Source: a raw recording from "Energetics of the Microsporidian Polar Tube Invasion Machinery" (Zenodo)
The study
The authors study the energetics of the polar tube, the invasion machinery of microsporidia. Live Anncaliia algerae spores are filmed in a germination (polar tube firing) assay in media with 0, 0.5, 1, 2, 3 or 4% methylcellulose, a thickener that raises viscosity; 0% is the control.

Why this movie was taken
It is one of many recordings collected across the methylcellulose series, here at 2%. One greyscale channel of high-speed transmitted light (exact contrast method uncertain); there is no fluorescent marker, and brightness reflects refraction and focus. Single panel, 58.8 by 25.0 µm, 0.1524 µm per pixel; 391 frames, 7.59 ms apart (about 132 per second), 0 to 2.96 s. Time 0 is only the clip start; the germination trigger, its timing and the temperature are unknown. The authors cropped the clip in space and time around one spore; other spores and their tubes may be in view, and no label marks the target. All frames were kept, with light smoothing and a fixed nonlinear contrast curve that boosts faint detail. Objects may move out of focus or out of the field.

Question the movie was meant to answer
What, if anything, does a spore and its polar tube do over time in medium of this viscosity?

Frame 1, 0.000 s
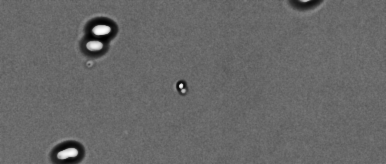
Anncaliia algerae spores lie in a thickened medium, apparently still loaded: each of the pair pressed side by side, and the lone spore nearby, has a strongly refractile, oval core, and no tube extends from any of them. A fourth spore is cut off by the field edge, and the lone spore's rim just touches the opposite edge. The bright cores are about 2.4 to 3 µm long inside wide dark rims, which exaggerate the spore outline through refraction and focus.

From other work, a chitin-rich wall encloses the infectious sporoplasm, a posterior vacuole and a polar tube coiled beneath the membrane and anchored at the anterior pole. Germination is thought to raise internal pressure, probably by water influx, until the tube bursts through the thin apical wall and everts like the finger of a glove, lengthening to many times the spore length; in this species the process is reported to take about 1.6 s (PMC10381864). The sporoplasm, nuclei included, then squeezes through it toward a host cell.

Methylcellulose at 2% should increase the viscous resistance this process works against, so tube speed and length test how the spore spends its energy. Whether any of these spores has been triggered internally cannot be seen. The tiny body beside the pair and the paired granule in open medium are too small to be intact spores; their identity is uncertain.

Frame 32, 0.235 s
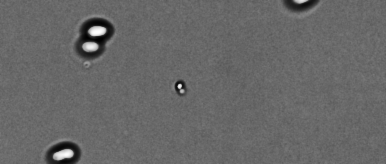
The spores remain ungerminated: both paired spores and the lone spore keep their bright, refractile cores and smooth outlines, and no polar tube emerges. Their contents therefore have not visibly discharged, although slow pressure build-up inside a rigid wall would not show here. The lone spore's outer rim is slightly clipped by the field edge, so a tube leaving that side could be missed.

The spores are being carried passively. The pair, the lone spore and the cut-off spore all shift about 0.65 µm in the same direction, steadily, at nearly 3 µm/s, with little rotation. Spores have no motility organelles, and recoil from firing would move one spore abruptly, so slow flow of the medium is the likely cause. The paired granule moves only about 0.2 µm and the tiny body about 0.4 to 0.5 µm, which suggests that they sit in slower fluid at another depth, perhaps nearer a glass surface. The tiny body is thus probably not attached to the pair, despite lying beside it. Any later tube extension must be measured relative to its drifting spore.

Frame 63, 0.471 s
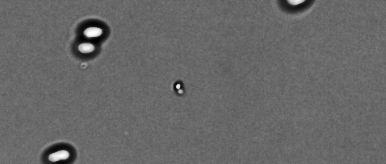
No spore has germinated yet. The pair and the lone spore keep their bright, refractile cores at constant size and contrast, and no tube breaks through any visible spore wall, so none shows discharge of its contents. This does not separate a dormant spore from one that has been triggered and is still building pressure, because the stiff wall could hide that stage. The cut-off spore can be judged only along its visible edge, and the lone spore's rim is clipped at the opposite edge.

Passive drift continues at almost the same speed, with the pair and the lone spore moving about 0.7 µm in the same direction, without a jerk that would suggest recoil. The two paired spores keep their spacing and angle, so they are probably stuck together or carried by the same layer of fluid. The tiny body falls a further 0.2 µm or so behind its neighbouring spore, which strengthens the view that it is separate and not an emerging tube tip.

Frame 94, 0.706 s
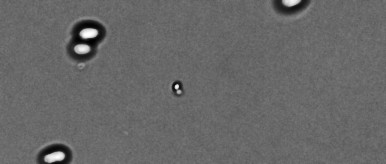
The spores are still ungerminated. Both paired spores and the visible part of the lone spore keep their bright, refractile cores, with no tube or expelled sporoplasm beside them. In other recordings, microsporidian tubes extend at tens to hundreds of µm/s, so a firing in focus during this interval should have left several µm of tube. The wait therefore looks real, whether the spores are dormant or building pressure unseen. The lone spore is the exception: its outer rim is clipped by the field edge, so a tube leaving that side could be missed.

Passive drift continues without a jerk, about 0.65 to 0.7 µm for the pair and the lone spore, while the pair keeps its spacing and angle. The tiny body moves about 0.4 µm and the paired granule about 0.2 µm, as before, which fits steady flow that differs with depth.

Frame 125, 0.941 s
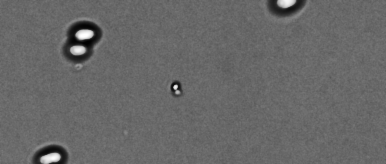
The spores have still not germinated. Both paired spores keep their bright, compact cores and smooth outlines, with no tube or released sporoplasm beside them, so nearly a second has now passed without visible firing. That does not show that 2% methylcellulose blocks germination: the medium mainly resists a tube once it is outside, and the time of triggering is unknown. Dormancy and hidden pressure build-up both remain possible.

Flow still carries the spores without a jerk, the pair and the lone spore moving about 0.7 µm. The tiny body moves less than 0.5 µm and slips further along the lower paired spore without lengthening, again unlike a tube anchored to it. The paired granule moves only about 0.2 µm.

Drift is also changing which spores can be judged. More of the cut-off spore has entered view and its exposed core is bright, as expected of an undischarged spore, while the lone spore is leaving and the field edge now clips its core.

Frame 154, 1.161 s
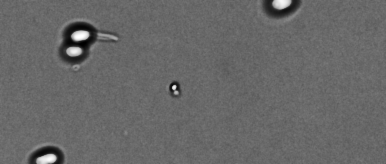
One spore has germinated. The upper spore of the pair fires its polar tube from one end of its long axis, which marks that end as the anterior pole. The tube first clears the dark rim between 1.047 and 1.085 s and reaches about 3 µm past it by 1.161 s. Its true exit was probably slightly earlier, hidden by the rim. This spore was therefore probably already primed and building pressure unseen while it looked dormant.

Measured against the drifting spore, the tip speeds up from roughly 20 to 45 µm/s, so the tube is not yet slowing in 2% methylcellulose. It bends slightly near the tip; its paired bright lines may be refraction at its edges, not its real width.

The firing spore's core stays bright and unshrunken, so most of its contents probably remain inside. The pair drifts on about 0.65 µm without visible recoil, and its partner, like the visible parts of the other spores, shows no firing.

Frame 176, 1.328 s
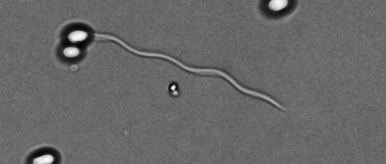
The polar tube is now in its rapid firing phase, growing from about 3 µm to roughly 32 µm beyond the spore's dark rim in 0.167 s. The advance accelerates strongly: the tip moves at about 50 µm/s early on, about 90 µm/s around 1.23 s, over 200 µm/s by 1.28 s and about 400 µm/s over the last 0.03 s, so 2% methylcellulose has not yet slowed it.

The bends already laid down near the spore keep their place to within about 0.1 µm while only the tip moves on. This supports eversion at the tip, with uneverted tube passing through the everted sleeve, and argues against the whole tube being pushed out from its base. The outer wall therefore hardly slides through the medium, so external drag need not rise steeply as the tube lengthens. Rising pressure or falling internal resistance could explain the acceleration. The regular waves may be a helical path seen in projection.

The spore begins to change with this surge. From about 1.25 s its core dims by a few per cent and grows slightly in outline, while the cores of its partner and the upper-edge spore stay steady, so focus drift is unlikely. Loss of stored tube and inflow of water would both lower refractivity this way, but most contents remain. From about 1.27 s the firing spore also stops drifting, although the upper-edge spore is still carried along: the lengthening tube probably anchors it through drag or contact. No backward recoil is visible. Its partner remains ungerminated.

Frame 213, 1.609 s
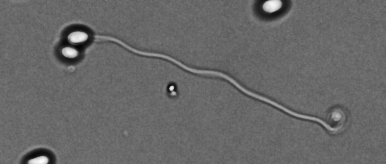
The polar tube passes abruptly from fast extension to slow, coiling growth. It reaches about 39 µm beyond the spore's rim by 1.351 s at roughly 300 to 350 µm/s, then its in-plane advance drops within one or two frames to about 40 to 60 µm/s and ends near 41 µm by 1.397 s. Growth has not simply stopped: the tip turns into a hook, runs a few µm further as a blurred arc at another depth, and from about 1.48 s that arc curls back toward focus.

By about 1.55 s the arc closes into a ring roughly 3 µm across around a brighter spot. Because the ring forms from an arc continuous with the shaft, it is most simply the tube's own end curling and seen partly end-on. An emerging droplet of sporoplasm is less likely, and the tube ends of spores fired in medium without methylcellulose curl up in the same way.

Material is already moving inside the laid-down shaft. From about 1.45 s a faint refractile feature slides toward the tip at roughly 35 µm/s, which fits cargo or uneverted tube travelling within the sleeve. The spore's core keeps dimming gently while its partner's does not, so contents are probably leaving or being diluted, although most remain.

The firing spore stays almost still, while the formerly cut-off spore at the upper edge and the original lone spore at the lower edge move another 0.8 to 0.9 µm. The tube probably tethers it through drag in slower fluid or contact near glass. Its ungerminated partner turns slightly against it, so the pair is not rigidly joined.

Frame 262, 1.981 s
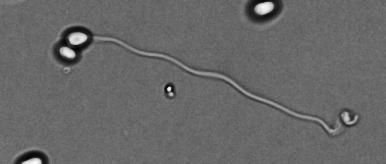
The polar tube is still growing slowly at its coiled end. From about 1.78 s a free tube end emerges from the lump beyond the hook and lengthens as a curved arm, adding about 1 µm between 1.81 and 1.98 s, or some 6 µm/s, roughly sixty times slower than the peak speed. Uncoiling could contribute, but a tip that goes on everting fits best, as the coiled tips of spores fired in medium without methylcellulose also send out a free end. The lump beside it has sharpened into bright, overlapping turns and shifted about 1.3 µm away from the hook, against the drift, which favours curled tube over a sporoplasm droplet.

Transport continues inside the everted shaft, whose waves stay in place. Faint refractile features keep entering from the spore and sliding toward the tip at about 30 µm/s, probably cargo in transit. The slow tip therefore does not mean the system is idle.

The spore is changing to match. Its core, already fading, now develops a distinct dimmer centre from about 1.85 s and becomes about 10% wider without shortening. Contents leaving through the tube, dilution by water or an expanding posterior vacuole could each do this; a small tilt could contribute, although the ungerminated partner's core barely dims. Most of the core remains, so it has not emptied.

The firing spore stays nearly anchored while its partner pivots about 15° against it.

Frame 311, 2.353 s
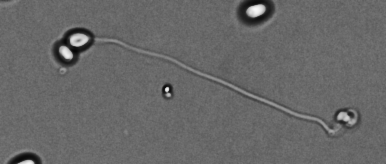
The germinated spore has probably begun delivering its cargo. The curved tube end first keeps lengthening, at about 10 to 20 µm/s, and curls almost into a closed loop by 2.125 s. Then, within about 8 ms, at 2.133 to 2.140 s, a compact, strongly refractile body bursts out at the coiled end. It enlarges to about 1.8 by 1.1 µm over the next 0.15 s and by 2.353 s shows two bright lobes, lying against the tube loop in a combined outline of about 4.4 by 3 µm. This fits emerging sporoplasm, although nuclei cannot be identified.

The shaft changes at the same moment. Its waves begin to flatten at about 2.13 s, and it loses roughly a quarter of its contrast by about 2.19 s while narrowing only slightly at this resolution. The half nearer the spore fades about 15 ms before the middle, as if the rear of the cargo passed outward. Cryo-electron tomography of another microsporidian likewise shows emptied tubes to be narrower than cargo-filled ones (PMC10931468). Falling pressure as the tube empties would explain all of this.

The waves flatten as the spore is drawn about 0.25 µm toward a hook that stays in place, so the visible tube shortens by roughly half a µm, probably by elastic recoil, rather than being pulled straight by flow. Rapid shortening after sporoplasm release is known from other germinations (PMC10468886). The spore's dim centre deepens into a dark slot, consistent with loss or rearrangement of its contents, but its bright periphery argues against complete emptying.

The partner keeps pivoting and, like the other visible spores, remains ungerminated.

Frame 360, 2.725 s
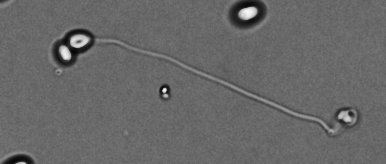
The germinated spore has passed its main discharge but is still settling inside. Its tube keeps the same path, its flattened waves do not return, and no second abrupt change like the one near 2.14 s occurs. Slow transport nevertheless goes on: from about 2.36 s a faint boundary between a dimmer stretch nearer the spore and a brighter stretch beyond it creeps toward the tip, from about 15 to 20 µm along the shaft, at some 35 µm/s at first and only about 2 µm/s by the end. This fits residual material driven by a dying pressure, although the contrast cannot identify it.

The spore also keeps changing. The slot in its core darkens from just above the level of the surrounding medium to below it and lengthens, while the bright periphery persists and the partner's core stays even. Continued loss of contents, or an enlarging vacuole, would explain this; incomplete emptying remains unresolved.

The probable sporoplasm beyond the hook keeps its size, its bright part about 2 by 1.1 µm, and its two lobes soften into one irregular patch. The persistent dark spot beside it lies inside the loop of curled tube, so it need not belong to the body. The body neither disperses nor drifts away, even as the upper-edge spore is carried about 1.3 µm, so it is probably still attached. The partner pivots about 15° further, and the other visible spores still show no firing. The tiny body drifts away from the partner, confirming that they are separate.

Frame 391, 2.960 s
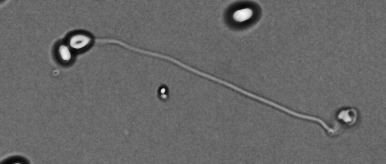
The germinated spore, its tube and the body at the far end have almost come to rest. The tube keeps its path, width and contrast, and the body keeps its size, irregular bright patch and the dark gap beside it within the tube loop. The faint boundary inside the shaft creeps on by only about half a µm, so residual transport has nearly ceased. The spore's dark slot has stopped deepening and its bright periphery persists, so how fully it emptied remains open.

Flow continues, carrying the upper-edge spore about 0.8 µm and even the slow paired granule about 0.3 µm, while the tube and both its ends move less than about 0.1 µm. Slow fluid alone explains this poorly, so the assembly is probably stuck to a surface. The partner still pivots, by a further 6° or so and more slowly than before, and remains ungerminated.

Overall, 2% methylcellulose let one spore extend about 39 µm of tube within about 0.3 s, let the coiled tip grow slowly for most of another 0.8 s, and then probably let it deliver sporoplasm. Without the control, this movie cannot show whether viscosity altered any step.

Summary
A microsporidian spore stores a coiled polar tube inside a stiff wall. From other work, internal pressure is thought to evert the tube and drive sporoplasm through it. Here all visible spores stayed refractile and drifted passively for about a second. The upper spore of the pair then fired: its tube cleared the spore's dark rim at about 1.07 s, reached about 3 µm by 1.161 s and 32 µm by 1.328 s, with the tip accelerating to roughly 400 µm/s. Laid-down bends kept their place while the tip advanced, which supports eversion at the tip. From about 1.25 s the spore's core began to dim, and from about 1.27 s the spore stopped drifting. Fast extension ended abruptly at about 39 µm, at 1.351 s. The tip then hooked, curled at another depth and grew slowly, visible from about 1.78 s as a lengthening arm, while faint features slid toward the tip inside the shaft at about 30 µm/s. At 2.133 to 2.140 s a compact refractile body burst out at the coiled end, probably sporoplasm. Around that moment the shaft lost contrast, straightened and shortened slightly. A dark slot deepened in the spore until about 2.7 s, and by 2.960 s the assembly was nearly still. No other visible spore fired.

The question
The movie answers the descriptive question clearly for extension and partly for delivery. In 2% methylcellulose one spore fired a shaft of about 41 µm plus a curled end of several more µm, most of it within about 0.3 s (absent at 0.706 s, 32 µm at 1.328 s, hooked far end at 1.981 s), then grew slowly until ejection about 0.8 s later. Delivery is probable: the far body appears in one step as the shaft fades and straightens, but no nuclei or membrane are identifiable. Total length is a minimum, because the end coils out of focus. The trigger time is unknown, so the other spores' inactivity says little. One recording without methylcellulose that I compared shows the same sequence of fast extension, coiled slow growth, sudden ejection, fading shaft and slotted spore, so none of these features is peculiar to thickened medium. Whether viscosity changes their speed or length is not answered: that needs many spores at each concentration.

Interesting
1. The tip accelerated until late in extension, then slowed from over 300 to about 50 µm/s within one or two frames and went on coiling. Rising pressure or falling internal friction could explain the acceleration; approaching the end of the fast-everting tube, surface contact or turning out of the focal plane could explain the slowdown. I am confident of the in-plane speeds, not of the cause. High-speed three-dimensional tracking across viscosities would test it.

2. The shaft faded and straightened together about 0.8 s after extension slowed, the spore-side half fading slightly before the middle, and the visible tube shortened by roughly half a µm. This may be elastic recoil as distending cargo left and pressure fell. The change is clear and tied to the body's appearance; the mechanism is likely but not proved. Imaging labelled tube protein with a sporoplasm or nuclear dye would show whether cargo exit coincides with it.

3. Cargo movement seems to span the whole slow phase. The spore's core began dimming during the fast extension, well before ejection, faint features travelled tipward inside the shaft before and after it, and the slot kept darkening afterwards. The timing is fairly certain; what the features are, and whether the slot is an expanding vacuole, wall buckling or a cleft in remaining contents, is a guess. Membrane and nuclear dyes, or electron microscopy of spores fixed at timed stages, could distinguish these.

